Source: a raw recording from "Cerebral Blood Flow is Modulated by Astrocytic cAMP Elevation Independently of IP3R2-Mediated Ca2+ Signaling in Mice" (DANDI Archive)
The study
The authors ask whether a rise in astrocyte cAMP changes the diameter of brain vessels, and whether this needs calcium release through the IP3 receptor type 2 (IP3R2). In test mice, cortical astrocytes express bPAC, a bacterial enzyme that makes cAMP under blue light.

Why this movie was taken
It is one of many recordings and belongs to the control group for the bPAC mice, given a 200 ms blue pulse. Male, 11 weeks, ketamine-xylazine anaesthesia; the raw metadata list an Itpr2 mutant strain, so the exact IP3R2 genotype is unsure. Somatosensory cortex is seen from above with a one-photon macroscope. Albumin-mScarlet labels blood plasma, so surface vessels are bright. Left: fluorescence. Right: smoothed change from the first 18 s (grey none, white brighter, black dimmer, ±5%). Bright lines along both walls mean widening, dark lines narrowing; one of each means movement. Clip 0 to 119.2 s, about 0.8 s per frame (4 raw frames averaged); blue light 18.9 to 19.1 s, and its camera leak can dim all vessels. Small sideways shifts and broad brightness changes were corrected; slow, even brightening may reflect background bleaching. One-photon imaging gives no depth sectioning. Scale not recorded.

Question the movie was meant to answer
In a control mouse, does vessel diameter or brightness change after a brief blue-light pulse, and if so where and when?

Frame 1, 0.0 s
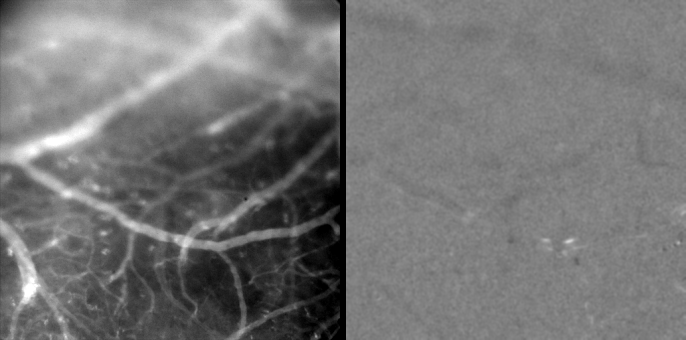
The pial vessels on this mouse's somatosensory cortex carry plasma labelled with albumin-mScarlet, so the signal outlines the lumen: broad trunks, their side branches and, between them, a finer network that feeds or drains the tissue below. The widest, blurred trunk is probably a vein or dural vessel lying out of focus; arteries and veins cannot be told apart securely from plasma label alone.

In arteries, ring-shaped smooth muscle sets diameter. Deeper in the cortex, astrocyte endfeet wrap the vessels and can release signals that relax or constrict that muscle. The study asks whether astrocyte cAMP, made by light-driven bPAC, acts on vessels this way, and whether IP3R2-dependent calcium release is needed. This control animal tests what the blue pulse does without bPAC-driven cAMP, through heat, light-evoked activity or spontaneous vasomotion, for example.

Now, about 19 s before the pulse, most vessels sit near their resting calibre under ketamine-xylazine and the change map is almost flat. The exception is the start of the lateral arm at the central vessel junction: short bright streaks lie on both its walls, one stronger than the other, and the lumen there is about 3 to 4% wider than its average over the first 18 s. This is probably slight local relaxation of smooth muscle, a spontaneous event well before any light, though so short a segment cannot exclude some movement.

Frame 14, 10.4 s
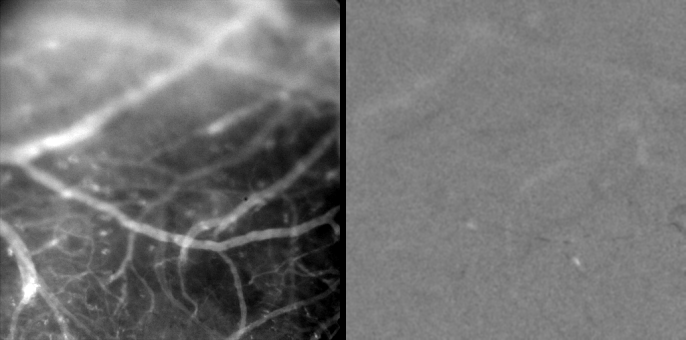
The vessels as a whole hold their resting calibre through this stretch before the pulse, with only brief local changes in tone. The slight widening at the start of the lateral arm subsides within about 3 s. At 4.0 to 4.8 s a short stretch low on the descending branch dims along both walls and is about 4% narrower than average, then recovers by about 6 s. A coordinated change in smooth muscle tone does not appear.

The faint signal of whole segments varies too. The blurred oblique vessel near the top brightens slightly at 3.2 s and dims by 4.8 s, and a mid-field vessel is now marginally brighter. Such quick reversals probably reflect changing plasma and red-cell content, since cells exclude the albumin label, or small focus shifts. Beside the large trunk, the tissue brightens faintly while the trunk's near flank dims, as a small shift would produce.

The origin of the descending branch goes from dark to bright by about 9 s, while a dark streak lies at the start of the arm. This one-sided exchange suggests slight movement or shifting streams of cells and plasma. Together these events set the spontaneous variability that any response to light must exceed.

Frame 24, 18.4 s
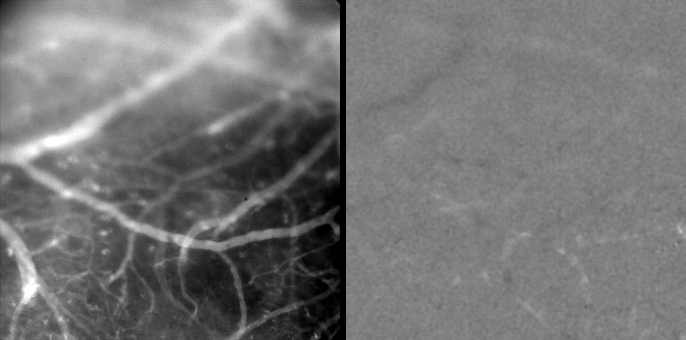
The vessels still show no large dilation or constriction as the pulse approaches, but the connected set around the junction begins to widen very slightly. Averaged over the curved vessel, its lateral arm and the descending branch, width rises from about 0.3% below baseline near 12 to 13 s to about 0.7% above it by 17.6 s, at the upper edge of earlier variation. The blurred trunk gains no matching wall lines. Beside it the tissue darkens from about 16 s while its near flank brightens in patches, roughly the reverse of 10.4 s. This opposite-signed pair suggests that the vessel or brain surface shifts slightly, or changes focus, with breathing or slow drift.

From 16 s, and more clearly at 18.4 s, short bright streaks appear around the central junction, along the descending branch and on one side of the lateral arm. Many are one-sided, so small displacement or more plasma in the lumen may contribute, but their timing with the measured rise makes slight spontaneous relaxation of the muscle plausible. Because they begin almost 3 s before the light, the pulse cannot have started them, and similar streaks later should not automatically count as a response.

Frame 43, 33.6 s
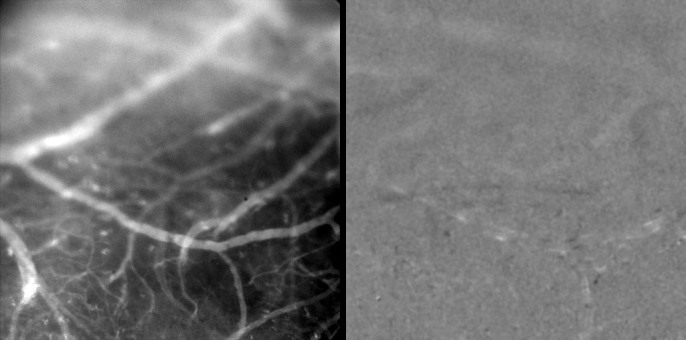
The connected set shows a small, brief widening just after the pulse, but its rise began before the light. At 20.8 s the descending branch is 3 to 4% wider than baseline, the lateral arm nearly 2% and the curved vessel about 1%, while other vessels in focus hold their width. The increase, already under way by 17.6 s, steepens after the light and is largely gone by 25.6 s. A second episode peaks near 31 s on the curved vessel, the far part of the arm and the descending branch. A middle stretch of that branch reaches about 9% at 30.4 s, with signal raised across the lumen and along both walls; at 33.6 s the episode is weaker and patchy.

Light alone can relax arteriolar smooth muscle in mice that express no light-driven protein (PMC5290324), so the pulse may have added to the first episode. Its start before the light, and a return after about 10 s without another pulse, fit spontaneous vasomotion: muscle relaxing and contracting in slow cycles, which would make this set probably arterial. Bright lines along both walls argue against sideways movement as the main cause. A thin vessel crossing the mid-field has been slightly dim since about 17 s and stays so, probably through its plasma content.

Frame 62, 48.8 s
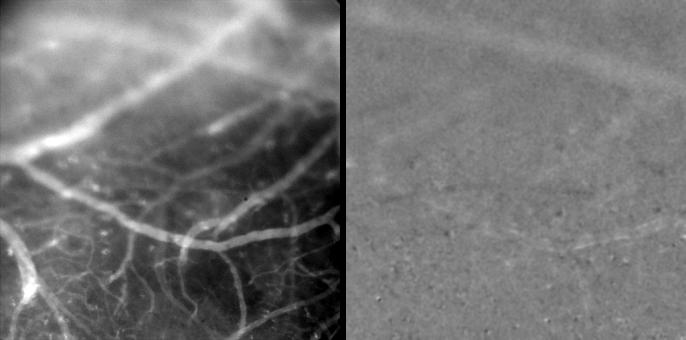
The lateral arm now goes through its largest widening so far, which is already past its peak at 48.8 s. Faint lines lie along both of its walls by 41 to 42 s. By 45.6 s the arm averages about 3% wider than baseline, about 6% next to the junction and over 4% toward the end fork, and by 48.8 s it is down to about 2% with thinner lines. A sideways shift would darken one wall, so slight relaxation of smooth muscle is the best reading. The middle stretch of the descending branch leads, about 8% wider at 41.6 s with both walls bright, and is easing while the arm peaks, so the segments are not fully in step.

Episodes near 21, 31 and 45 s, the first starting before the light, favour slow spontaneous vasomotion over a pulse response, though three irregular cycles are few. The vessel nearest the light in time was not the one that widened most: the arm's maximum comes some 26 s after the pulse.

The thin crossing vessel stays slightly dim throughout. The blurred oblique vessel brightens across its width at 48.8 s, as it did more faintly before, probably through plasma content or focus; its walls are too blurred to judge diameter.

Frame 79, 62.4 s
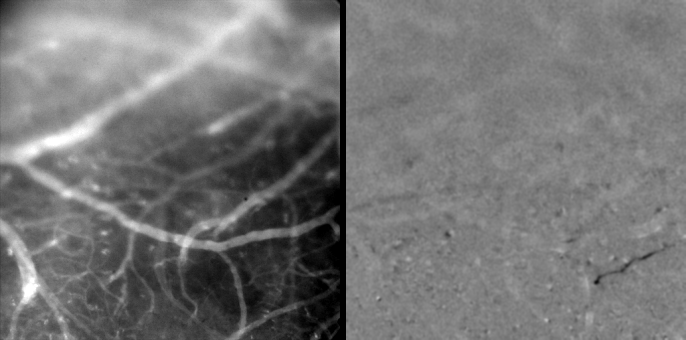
A thin side vessel, running below the lateral arm from near its end fork to a small bulb where it probably dives, suddenly loses about half of its plasma signal. Its lateral end brightens from 58.4 to 60.0 s while the rest dims faintly; then, within 0.8 s, the vessel is sharply dark along its length at 60.8 s, and it stays so at 62.4 s. The neighbours do not share the loss. Red cells, which exclude labelled plasma, probably filled a lumen that had been plasma-rich, either packed in a stall or arriving as flow resumed; the plasma label cannot say which. Local constriction could look similar at this width. Coming over 40 s after the pulse, it is weakly tied to the light.

The larger vessels continue local vasomotion. On the descending branch a middle stretch is about 7% wider at 52.8 to 53.6 s, and a separate stretch farther along reaches about 10% at 59.2 to 60.0 s, each with both walls bright. Between them, at 56.0 to 56.8 s, the far part of the arm widens by nearly 5%. Smooth muscle is probably relaxing at separate sites in turn, which continues to argue against one pulse-locked response.

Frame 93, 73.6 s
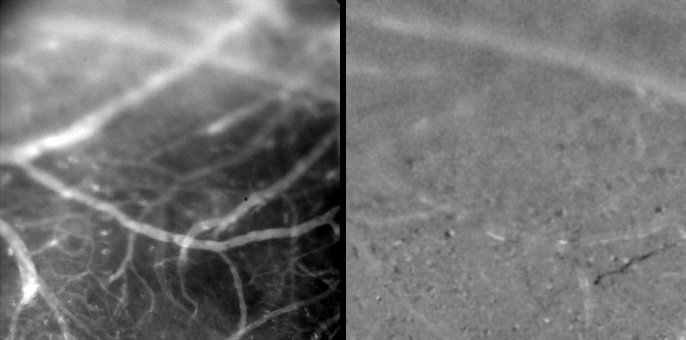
Plasma content now seems to vary between vessels. The blurred mid-field vessel brightens along most of its length at 64.0 to 64.8 s, is faint at 65.6 s, brightens again at 66.4 s and leaves only a trace by 68.0 s. These are two short pulses rather than one stretch drifting along it, and suggest brief falls in red-cell fraction, though focus could contribute. The blurred oblique vessel brightens at 66.4 s, subsides and returns strongly at 73.6 s. None shows separate wall lines, so these are not evidence of dilation.

A faint vessel running close beside the thin crossing vessel has brightened since about 60 s and stays bright along its near part, toward the large trunk, while its far part fades after about 70 s. The crossing vessel itself remains slightly dim. Such opposite, slow changes in adjacent vessels fit different plasma contents better than a shared focus shift.

The thin side vessel stays dark at a steady level, now for about 13 s, too long for a brief passage of cells. Around the junction, arm and descending branch, weak streaks still come and go, continuing the apparent vasomotion without a new pulse-locked response.

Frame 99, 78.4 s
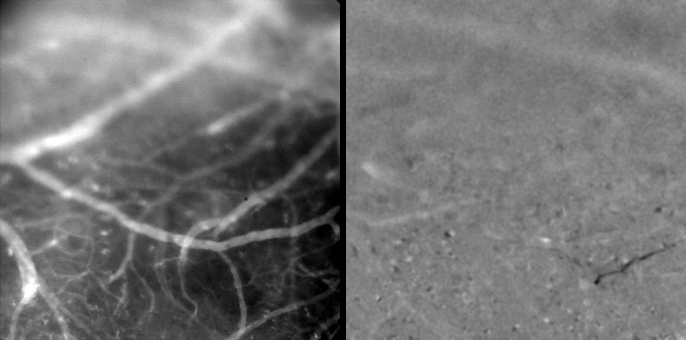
The connected set narrows slightly together. From a shared mild widening near 74 s, averaging a little over 1%, the curved vessel, arm and descending branch fall back to or just below baseline by 78.4 s, as their bright streaks weaken. The upper descending branch becomes about 3% narrower than baseline, with a faint dark line along it. One wall is marked more than the other, so movement may contribute, but the matching fall in width along three segments suggests that smooth muscle is regaining tone in part of a vasomotion cycle.

The plasma-rich phase in the blurred oblique vessel passes. Its brightening peaks across the full width at 74.4 s, lingers mainly in the part farther from the large trunk at 75.2 s and is faint by 76.0 s. This order hints at altered blood moving along the lumen, but a tilt in focus could look similar, and the walls show no separate lines.

The thin side vessel has remained dark for about 18 s. Where the curved vessel leaves the large trunk, a patch brightens from 77.6 s, perhaps as plasma and cell streams rearrange. Nothing here suggests a delayed light response.

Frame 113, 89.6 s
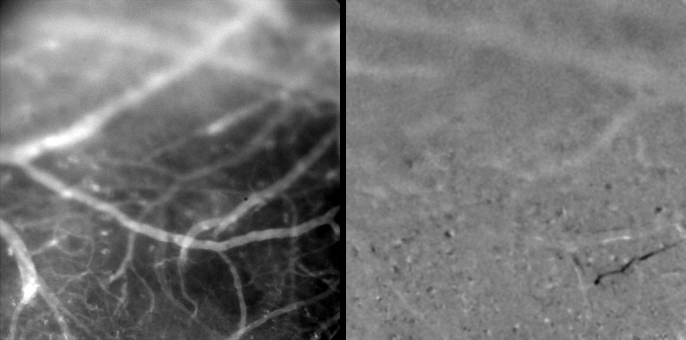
The connected set reaches its narrowest point and begins to widen again: averaged over the curved vessel, arm and descending branch, width is about 1% below baseline near 86 s and back at baseline by 89.6 s. This fits another slow turn of vasomotion. By 89.6 s the arm and upper descending branch also carry adjacent bright and dark lines, so slight displacement is superimposed.

Plasma content rises again in the blurred mid-field vessel: much of its length brightens at 84 to 85.6 s, weakens at 88.0 s and returns strongly by 89.6 s. The adjoining part of the oblique vessel also brightens, so a shared fall in red-cell fraction or a focus change is possible here. Blood usually crosses such a length within about a second, so waxing and waning over several seconds is better read as changing composition than as one stretch in transit. No paired wall lines show dilation.

The bright patch at the curved vessel's origin lies farther from the trunk by 82.4 s, mainly along one wall, and is nearly gone by 85.6 s, too slow for simple transit at normal flow; rearranged cell streams or movement are likelier. The thin side vessel has stayed evenly dark for nearly 30 s, a lasting change in its contents or width. No shared delayed light response emerges.

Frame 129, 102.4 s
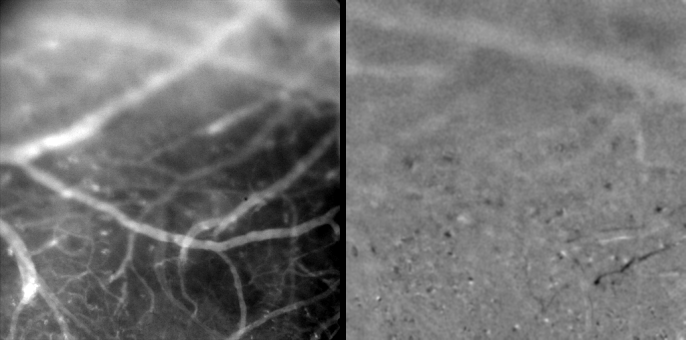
The blurred upper vessels now alternate between bright and faint within about 2 s, so their changes are better read as recurring fluctuation than as sustained plasma-rich phases. The oblique and mid-field vessels fade together at 92.0 s and again at 98.4 s, but they often part: the mid-field vessel returns first at 93.6 s, and at 102.4 s it is weak while the oblique vessel and a small side vessel stay bright. Over the recording so far their fast changes do not keep time with each other, so a shared focus shift cannot be the main cause and separate changes in plasma content are likelier. None shows paired wall lines.

The connected set continues to change at particular sites. On the curved vessel, a spot that was also wide near 30 s swells by up to about 10% from 96.0 to 100.0 s, mostly at one wall, then subsides over several seconds; its fixed place argues against transit of cells. On the middle of the arm, one wall brightens near 91 s and again near 101 s at the same place, with a dark line opposite, so displacement contributes there.

The thin side vessel remains dark with only small fluctuations, so its plasma signal has not recovered. No delayed light response appears.

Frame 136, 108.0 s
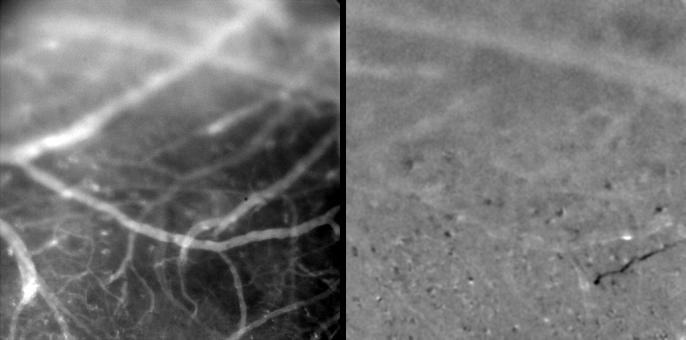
The connected set widens together again, slightly: from about baseline at 103 s, the curved vessel, arm and descending branch average nearly 1.5% wider by 108.0 s. On the descending branch the middle stretch that widened at about 30, 42 and 53 s is again some 6% wider, with both walls bright. Nearly 90 s after the pulse and with no new stimulus, this return at a familiar site fits spontaneous vasomotion rather than a response to light.

On the lateral arm, long streaks weaken, then one brightens at 107.2 s and shrinks to a compact spot by 108.0 s, at the same place as near 91 and 101 s. Only one wall is marked, so a local outward bulge, shifting cell streams or movement remain possible there.

The oblique and mid-field vessels are both faint around 105.6 s and brighter again by 107.2 s, but such agreement is occasional. The small side vessel near their meeting point fades by 104.0 to 105.6 s and does not return with them, so its own plasma content probably changes. The thin side vessel stays evenly dark, which fits a stable new state of its lumen better than repeated stalling and recovery.

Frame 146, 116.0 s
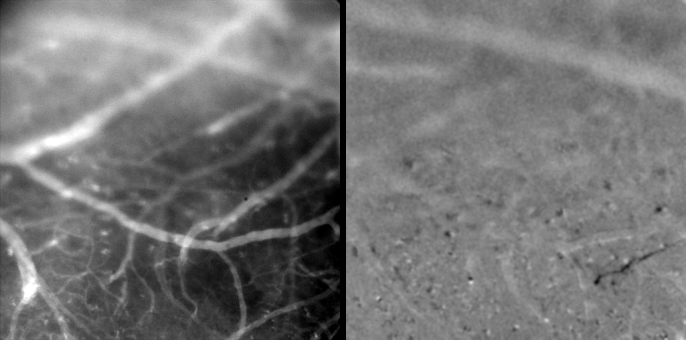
The connected set narrows back from its small shared widening, nearly 97 s after the pulse: the average falls from about 1.4% at 108.0 s to about 0.8% at 116.0 s. The middle stretch of the descending branch is still about 7% wider at 109.6 s, with both walls bright, and is near baseline by 114 s.

The lateral arm's compact bright spot holds its place through 109.6 s, then gives way to a longer streak by 110.4 to 112.0 s. At 113.6 s the signal is strongest near the junction along one wall while the opposite wall is darkened, the pattern of slight displacement. By 116.0 s faint lines partly lie side by side along the arm, too weak to separate slight relaxation from movement.

The small branches below the junction brighten faintly at 113.6 s and again at 116.0 s, probably through plasma content or slight movement. The oblique vessel brightens around 110 s, weakens and returns by 116.0 s, while the mid-field vessel fades and does not return with it, so shared focus shifts alone cannot explain both. The thin side vessel stays dark at the level it reached at 60.8 s, with no recovery of plasma signal. Still no sustained light response appears.

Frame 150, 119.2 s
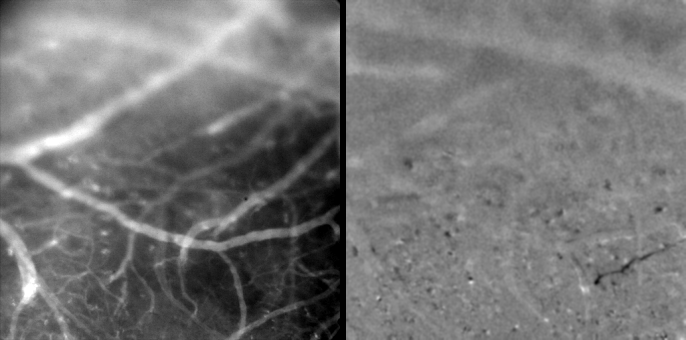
The surface network ends the recording close to its starting calibre, with small local fluctuations still under way. On the descending branch, a short streak strengthens from 118.4 s and ends in a compact bright spot by 119.2 s, at about the middle stretch that has widened repeatedly. The lumen there is about 5% wider, with one wall brighter than the other, so renewed local relaxation of muscle is likely but some movement may contribute. The arm's faint lines meanwhile weaken.

The oblique vessel keeps its raised signal to about 118.4 s, then fades, while a faint vessel beyond the large trunk stays bright, so a uniform focus shift is not enough. The thin side vessel remains continuously dark at about half its original signal, nearly a minute after the loss.

Over the 100 s after the pulse, the curved vessel, arm and descending branch wax and wane by a few percent, partly together and partly site by site, while vessels outside this set stay steadier. Some of this was already present before the light. The small shared widening at 20.8 s is close enough to the pulse that a minor light effect cannot be excluded from one recording.

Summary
Pial vessels feed and drain this cortex. Smooth muscle sets arterial calibre, and labelled plasma fills the lumen around unlabelled red cells, so its signal can change with width, red-cell fraction, movement or focus. Before the pulse the vessels held near resting calibre apart from brief local changes, such as a 3 to 4% widening of the arm's start at 0 s and a similar narrowing low on the descending branch at 4 to 5 s. From about 17 s the curved vessel, lateral arm and descending branch began to widen together. After the light (18.9 to 19.1 s) this peaked at 20.8 s at 1 to 4% and was largely gone by 25.6 s. Further episodes followed near 31 and 45 s, when the arm averaged about 3% wider with both walls bright, then a shared narrowing to about 1% below baseline near 86 s and a small widening near 108 s. Single sites swelled by 5 to 10% in turn. These vessels are partly in step with each other and others are not, as in arterial vasomotion. Within 0.8 s, between 60.0 and 60.8 s, a thin side vessel lost about half its plasma signal and did not recover. From about 64 s the blurred upper vessels brightened and faded mostly independently, probably through plasma content.

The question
No sustained change in diameter follows the pulse. A brief, shared widening of 1 to 4% on the curved vessel, arm and descending branch peaks about 2 s after it, at 20.8 s. It was already rising before the light, and similar or larger changes return at 30.4, 45.6 and 60.0 s without another pulse, so spontaneous vasomotion is the likelier cause. Light alone can dilate arterioles in mice without light-driven proteins (PMC5290324), so a small contribution cannot be excluded. Brightness changes locally, most strongly in the thin side vessel at 60.8 s, over 40 s after the pulse. The movie answers the question partly: one recording has a short baseline, and the uncertain IP3R2 genotype limits what this control represents.

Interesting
1. One thin vessel loses half its plasma signal in under a second and stays dark to the end, while its neighbours do not. Another recording of this mouse shows it equally dim throughout, so the dim state is lasting or usual rather than a brief stall. Red cells may have packed it, or entered a lumen previously filled mainly with plasma; constriction is also possible. I am confident of the loss, not of its cause. Two-photon line scans would show red-cell flow and lumen width; labelled leukocytes or platelets would reveal a plug.

2. Widening recurs at fixed sites. The middle of the descending branch swells by 5 to 9% near 30, 42, 53, 109 and 119 s, usually with both walls bright, and a spot on the curved vessel near 30 and 98 s. Patches of smooth muscle may relax repeatedly; confidence is moderate for the descending branch, lower where only one wall changes. Longer baselines and smooth-muscle calcium imaging, with and without light, would test this.

3. The oblique and mid-field vessels brighten and fade over seconds, but their fast changes are uncorrelated, so shared focus shifts are not the main cause. Red-cell fraction probably varies between vessels; confidence is moderate. Imaging labelled red cells with plasma, while recording breathing and focus, would test it.

